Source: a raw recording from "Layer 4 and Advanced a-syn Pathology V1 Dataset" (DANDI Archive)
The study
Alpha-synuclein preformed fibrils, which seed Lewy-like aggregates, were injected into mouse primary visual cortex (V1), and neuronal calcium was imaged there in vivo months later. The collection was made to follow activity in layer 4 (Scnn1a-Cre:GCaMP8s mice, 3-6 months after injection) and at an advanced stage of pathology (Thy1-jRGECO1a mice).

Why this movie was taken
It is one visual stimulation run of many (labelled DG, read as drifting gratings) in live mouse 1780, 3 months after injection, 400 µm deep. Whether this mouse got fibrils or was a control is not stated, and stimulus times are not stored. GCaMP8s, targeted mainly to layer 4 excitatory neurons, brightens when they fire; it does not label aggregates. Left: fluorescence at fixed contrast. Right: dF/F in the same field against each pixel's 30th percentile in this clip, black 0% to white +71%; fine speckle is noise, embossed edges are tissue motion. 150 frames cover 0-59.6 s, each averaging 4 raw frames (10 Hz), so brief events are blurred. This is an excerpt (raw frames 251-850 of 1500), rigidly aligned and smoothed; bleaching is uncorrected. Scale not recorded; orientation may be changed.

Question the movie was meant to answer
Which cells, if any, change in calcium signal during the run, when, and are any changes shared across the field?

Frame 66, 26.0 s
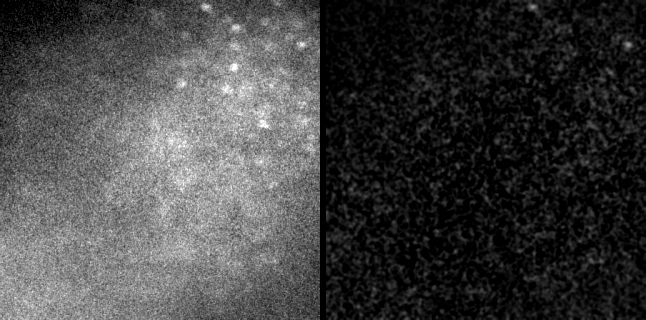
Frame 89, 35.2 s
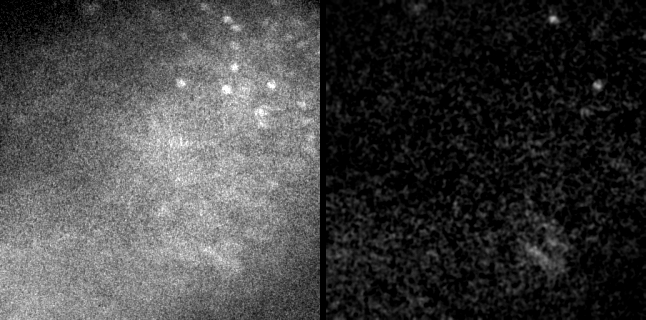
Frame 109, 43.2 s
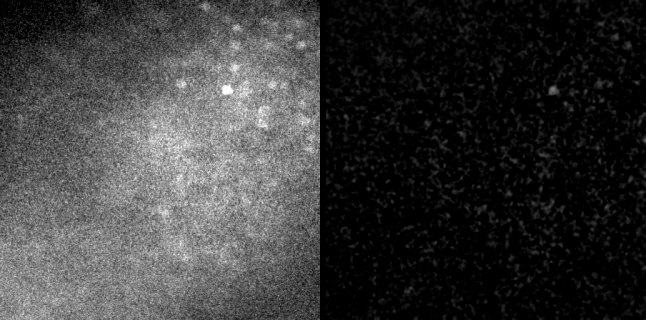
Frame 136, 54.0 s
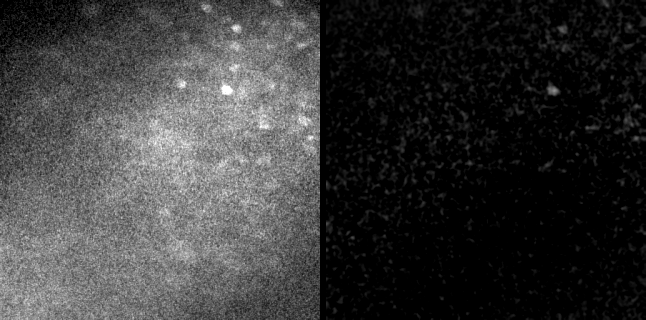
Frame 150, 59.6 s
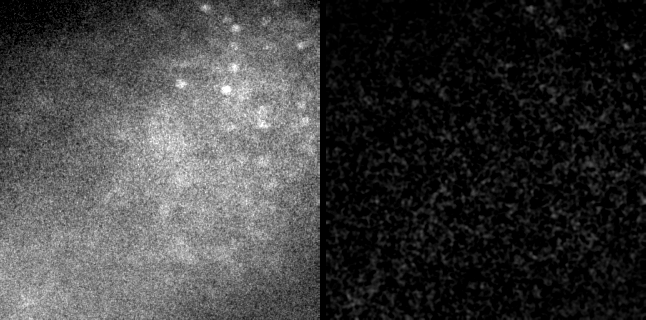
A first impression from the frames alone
Cells respond on several consecutive 4 s cycles, then hand over to another cell. Seen: the between-row-and-edge soma is raised at about 30, 34, 38.8 and 42.4 s, four successive cycles, going moderate, strong, moderate, weak. As it wanes at 42.4 s, the lowest row soma starts its own run near 42, 46, 50 and 54-55 s. Shorter runs also occur: one lower soma at 11.6 and 15.2 s, the lower patch near 35 and 39 s. Inference: a cell's participation has a slow envelope of roughly 8-16 s laid over the shared rhythm. Randomly interleaved gratings would rarely call the same cell four times running. Blocked stimuli, slow excitability changes or shifting local inhibition could produce this. Only a few cells were followed, so chance is not excluded.

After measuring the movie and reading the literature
Some cells answer several stimulus cycles in a row
In this one-minute clip of mouse visual cortex, 8 of 26 nerve-cell sites tend to respond on neighbouring beats of a 4-second rhythm more than chance predicts, but the apparent hand-over from one cell to the next is no more than coincidence, and without the stimulus list the cause is untested.

What cannot be tested comes first. There is no stimulus list, no running or pupil record, no treatment label, and only 600 of 1500 raw frames. The cause of what follows is therefore inferred.

The runs are in the pixels. The cell between the bright row and the edge fires at about 30, 34, 39 and 42 s. The lowest cell of the row is nearly silent until 42 s, then fires around 43, 46, 50 and 54-56 s. Across the clip, 8 of 26 sites respond on neighbouring cycles more than their own shuffles do, where 1.3 are expected. Adjacent responses number 36 against 25 (p=0.003) and survive correction for choice of cycle phase.

The result has limits. It is carried mainly by a few strong cells: at the looser threshold it fades without the four strongest (p=0.47), and nearby cycle lengths also give an excess. Activity stays correlated to about 8 s and not to 10 s, the short end of the proposed 8-16 s. The hand-over is rejected as more than coincidence: 37 off/on coincidences against 56 expected.

Three of four other stimulation movies show a modest excess, one from the same mouse shows none with low power, and none has a significant count of individual cells. The spontaneous movie also shows slow persistence and, averaged over phases, runs. Slow bouts thus need no stimulus block, although that movie is from another mouse.

The 4 s beat is probably stimulus-locked: its phase, counted from recording start, clusters over five runs (p=0.003). Against this, the spontaneous run falls at a similar phase, though it has no 4 s power excess.

Processing could shape but hardly create the runs. Four-frame averaging hides brief events. The clip's own 30th-percentile baseline with clipping at zero hides dips, and saturation limits amplitudes. The 60 s excerpt allows only 14 full cycles, so a slow trend can look like a bout. Shifts are at most 0.3 px and structure is stable.

The ordinary account fits best: a stimulus drive scaled by slow changes in responsiveness, partly shared among cells. Models of mouse V1 already include unit-specific slow drift and shared gain (PMC11575896). Repeated gratings remain the main rival. What is left as new is only a description in one clip.

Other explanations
1. Stimulus order (same or neighbouring gratings on successive cycles), about 0.27. For: groups of cells share events here (between soma with patch, 34-43 s; lowest row soma with side soma, 50 and 56 s). Against: no recurring lag or common block boundary across movies. Not excluded: 14 cycles, no log.
2. Chance or selection of a few cells, about 0.08. Against: 8 of 26 sites, phase-corrected p<=0.02. For: weakening at 10 % when strong cells are dropped, no strong repeat elsewhere.
3. Focus drift, bleaching, saturation or display processing, about 0.04.
4. Hand-over by shifting local inhibition: about 0.01; coincidences below expectation (37 vs 56).

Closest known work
Nearest, passages opened: PMC11575896. Mouse V1 grating responses are modelled by stimulus drive, unit-specific slow drift and a shared trial-to-trial gain correlated with running. Same: slow responsiveness change over stimulus drive in mouse V1. Differs: spikes, drift over the whole experiment, no run-length test seen. Left as new: only the description of 4 s-cycle runs in 8 of 26 sites of one layer 4-targeted calcium clip.
PMC8397750 (passages opened): mouse V1 calcium gain varies over trials and weeks; natural movies.
PMC4534383 (keyword search gave no match; abstract read): shared gain and offset in visual cortex.
PMC11076042 (abstract only): model of drift from slow excitability changes.
PMC8643497 (passages opened): fibril-seeded mice, raised activity and synchrony in somatosensory layer 2/3; no runs in the passages read.

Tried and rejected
Left-panel traces of bright cells: saturated. Run test on whole-cycle level: positive in every movie, shows only slow autocorrelation. Automatic mean-image sites with left-panel traces: evoked lag-1 excess 0.136, p=0.002 here, -0.048 to 0.013 and not significant in the other five. Hand-over: negative. Cyclic stimulus order: no consistent lag; an isolated lag-8 excess in 366 (0.129, p=0.014) was not seen with right-panel sites (-0.01). Drift: negative. Not runnable: stimulus log, behaviour, remaining 900 raw frames.

